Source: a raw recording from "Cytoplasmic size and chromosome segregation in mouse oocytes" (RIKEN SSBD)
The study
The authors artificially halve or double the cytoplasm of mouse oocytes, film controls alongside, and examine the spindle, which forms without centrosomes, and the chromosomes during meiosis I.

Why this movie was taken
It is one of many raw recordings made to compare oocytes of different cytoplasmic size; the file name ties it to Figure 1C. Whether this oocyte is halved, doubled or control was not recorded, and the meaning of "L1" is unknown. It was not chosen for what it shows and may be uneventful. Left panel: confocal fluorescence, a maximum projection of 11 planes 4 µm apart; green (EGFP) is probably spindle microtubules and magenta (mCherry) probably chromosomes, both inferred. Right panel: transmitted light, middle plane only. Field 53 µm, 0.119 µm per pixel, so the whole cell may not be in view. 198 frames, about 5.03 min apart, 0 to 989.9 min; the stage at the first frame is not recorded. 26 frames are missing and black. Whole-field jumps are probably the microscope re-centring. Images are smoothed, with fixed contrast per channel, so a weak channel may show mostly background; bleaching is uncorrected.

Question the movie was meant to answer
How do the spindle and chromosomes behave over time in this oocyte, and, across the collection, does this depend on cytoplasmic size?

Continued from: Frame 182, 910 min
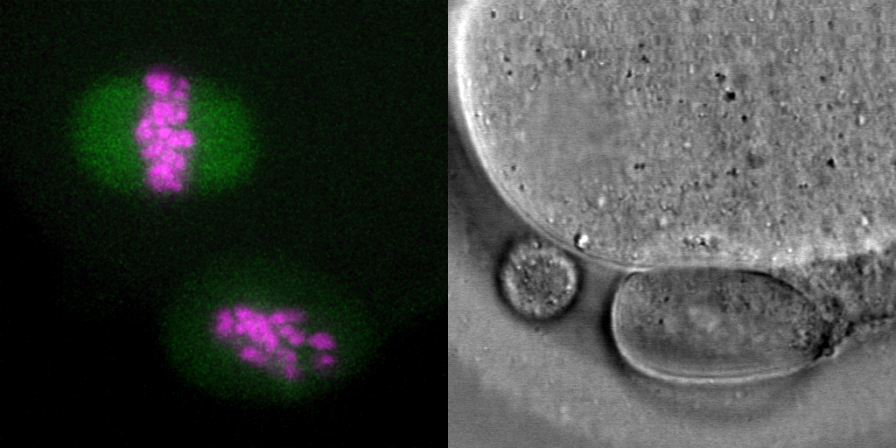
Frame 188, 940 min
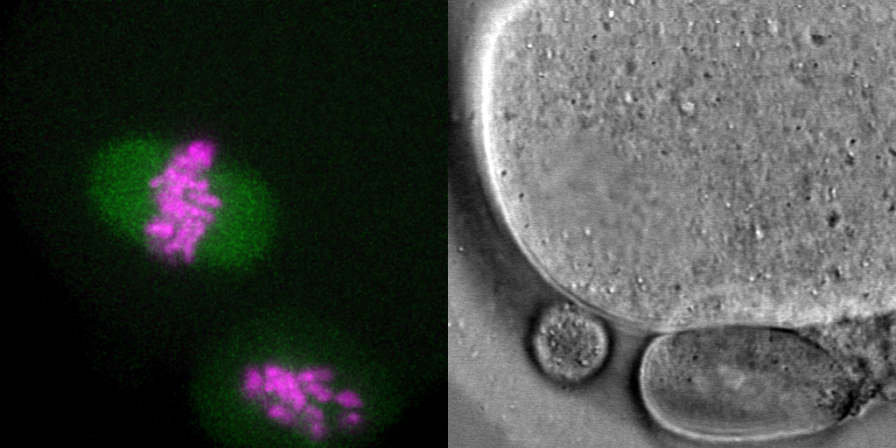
The oocyte keeps its metaphase II spindle and the sister chromatids stay together, so the arrest continues about 200 minutes after the dyads gathered into a band. The plate loosens once more, from about 6 to 7 µm deep to nearly 9 µm at 925 min, when many dyads appear as short rods lying along the spindle axis. By 935 min it has tightened to roughly 7 µm. No gap crosses the plate and presumed microtubules flank both sides, so this repeats the earlier reversible stretching, probably dyads shifting under kinetochore tension, with tilt contributing.

After 925 min the spindle axis turns by about 20° and the plate turns with it, while spindle length stays near 22 to 23 µm and the nearer pole about 5 µm from the cortex. The polar body's chromosomes hardly change their arrangement, which again favours pivoting inside the oocyte, perhaps through cytoplasmic flow or cortical actin. At 940 min a chromosome group at the plate's rim again protrudes beyond the detectable microtubules, but remains in line with the plate.

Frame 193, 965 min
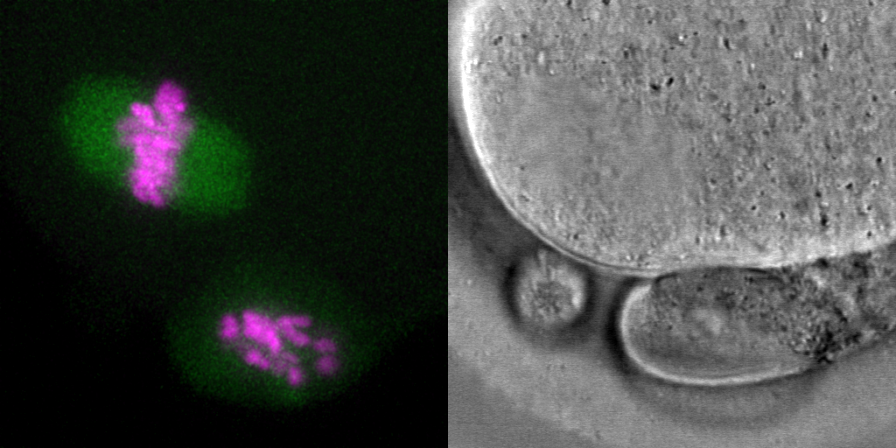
The oocyte is still holding metaphase II, about 230 minutes after its dyads first gathered into a band, and again a few chromosomes move off the plate without sister separation. At 955 min a blunt chromosome group juts toward the pole nearer the cortex. By 960 min it resolves into at least two thin arms reaching roughly 2 to 3 µm beyond the plate, and by 965 min they have merged into a broad shoulder. Presumed microtubules flank both sides throughout, so unequal kinetochore pulls or flexing chromosome arms under intact cohesion fit better than anaphase II. The polar body's chromosomes and the small fragment also come into different focus at 960 min alone, so a brief shift in depth probably made the arms clearer.

The plate's slant changes by 10 to 15° while the spindle axis turns little, which suggests dyads shifting unevenly across the plate. The spindle's projected length edges up, from about 21 to 22 µm at half its peak signal, and the nearer pole stays 4 to 5 µm from the cortex. The polar body still shows no distinct spindle.

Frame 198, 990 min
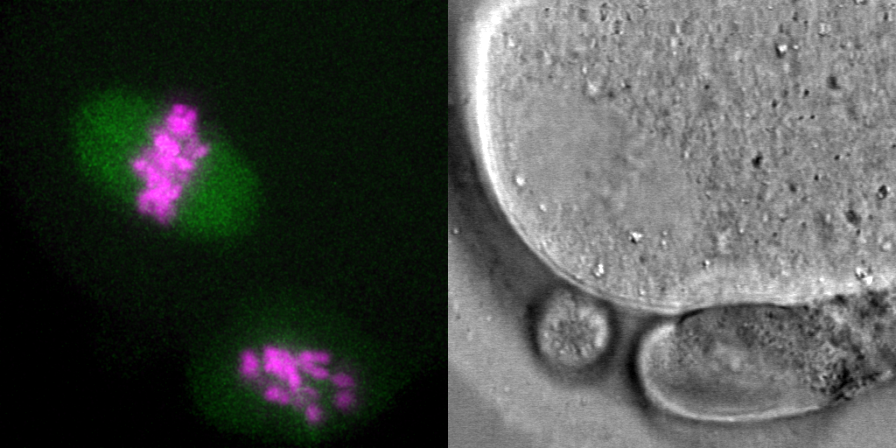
The oocyte ends the recording still holding a bipolar metaphase II spindle, about 255 minutes after its dyads first gathered into a band, with no visible sister separation. The shoulder of chromosomes seen at 965 min dims to a blurred projection at 970 min, probably out of focus between planes, and is gone by 980 min, while the plate turns to lie more nearly across the spindle axis. Its dyads loosen into distinct bodies by 980 min, about 8 µm deep along the spindle, then regroup by 985 to 990 min with one or two small projections. Kinetochore pulls correcting dyad position while cohesion holds would fit, though tilt and focus contribute.

The nearer pole stays about 4 µm from the cortex. Since 734 min the spindle has lengthened in projection from about 19 to 22 µm, with little change in width, by slow growth or loss of tilt. Its axis, which pointed at the cortex around 789 min, has swung about 30° and now runs closer to parallel with it, the orientation that metaphase II mouse oocytes actively maintain [PMC8448345].

The polar body's chromosomes barely rearrange and still lack a distinct spindle.

This oocyte thus completed meiosis I, with a polar body of ordinary width, and probably entered normal arrest. Accurate homologue segregation was not established, and without its size class nothing can be attributed to cytoplasmic volume.

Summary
A mouse oocyte builds its spindle without centrosomes, and cohesion holds chromosomes together while kinetochore pulls align them. This oocyte began with an intact germinal vesicle, which broke down between 30 and 35 min. By 80 min its presumed microtubules formed a column nearly 30 µm long, with chromosomes mostly around the two ends. The chromosomes then congressed into a loose plate by 382 min, and the spindle tilted steeply toward the viewer by about 450 min.

Homologues separated between 543 and 548 min, about 8.5 hours after envelope breakdown, presumably through APC/C and separase. A polar lobe was bulging out from 548 min, with bright presumed microtubules between the chromosome sets by 563 min. No nucleus re-formed. The oocyte's retained set opened around new microtubules by 633 min, lay on a spindle by 653 min, and formed a plate by 729 to 734 min. The plate's depth fluctuated until 990 min with no visible sister separation, consistent with metaphase II arrest, which Emi2 normally maintains. Meanwhile the spindle lengthened slightly in projection, from about 19 to 22 µm, and came to lie more nearly parallel to the cortex. The polar body's chromosomes stayed condensed but lost any distinct microtubule array.

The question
Partly. For this oocyte, the sequence is clear: spindle assembly (by 80 min), congression (126 to 382 min), anaphase I (543 to 568 min), meiosis II spindle assembly (633 to 653 min) and a maintained metaphase II-like plate (734 to 990 min). Segregation accuracy is not answered: overlap around 548 to 618 min hid individual chromosomes, and several bodies lay in the polar body's microtubules afterwards, so laggards and unequal sets cannot be excluded. Alignment before anaphase was seen mostly along a steep tilt, with one partial side view at 523 min, so bodies off the plate could be hidden.

Dependence on cytoplasmic size is not answered. Three other recordings from the collection were compared, but no size class is recorded for any of them, and tilt limits length measurements.

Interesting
1. The spindle elongated within about 45 min of envelope breakdown, with chromosomes at both ends, whereas in three other recordings the microtubule mass stayed nearly round until roughly one to two and a half hours after breakdown. Bipolarity may here have preceded stable kinetochore attachment. The early timing is fairly certain, its cause is not. Test: image kinetochores and spindle poles in 3D, with kinesin-5 or chromokinesin inhibited, across size classes.

2. The polar body, about 28 to 31 µm wide and so ordinary for mouse oocytes [PMC7341875], briefly held a spindle-like microtubule array (698 min) that faded by 764 min. Polar bodies in two other recordings also formed such arrays, and in one it was still visible more than three hours later. Inherited cytoplasm may support assembly, with maintenance varying between polar bodies. A true spindle is uncertain here, since central-spindle remnants could look similar. Test: measure volumes in 3D, stain poles and kinetochores, and relate array lifetime to polar body volume and CDK1 activity.

3. The metaphase II plate varied in depth by about 1 µm around 8 µm while the spindle pivoted (789 to 990 min). The changes had almost no memory from one frame to the next, and the plate looked deeper when it was dimmer, so focus, tilt and the 4 µm plane spacing explain part of them. Single dyads did jut out and return, probably under unequal kinetochore pulls; I am only moderately confident. Test: track sister kinetochores with faster, finer depth sampling, and perturb actin to see whether pivoting and plate fluctuations separate.

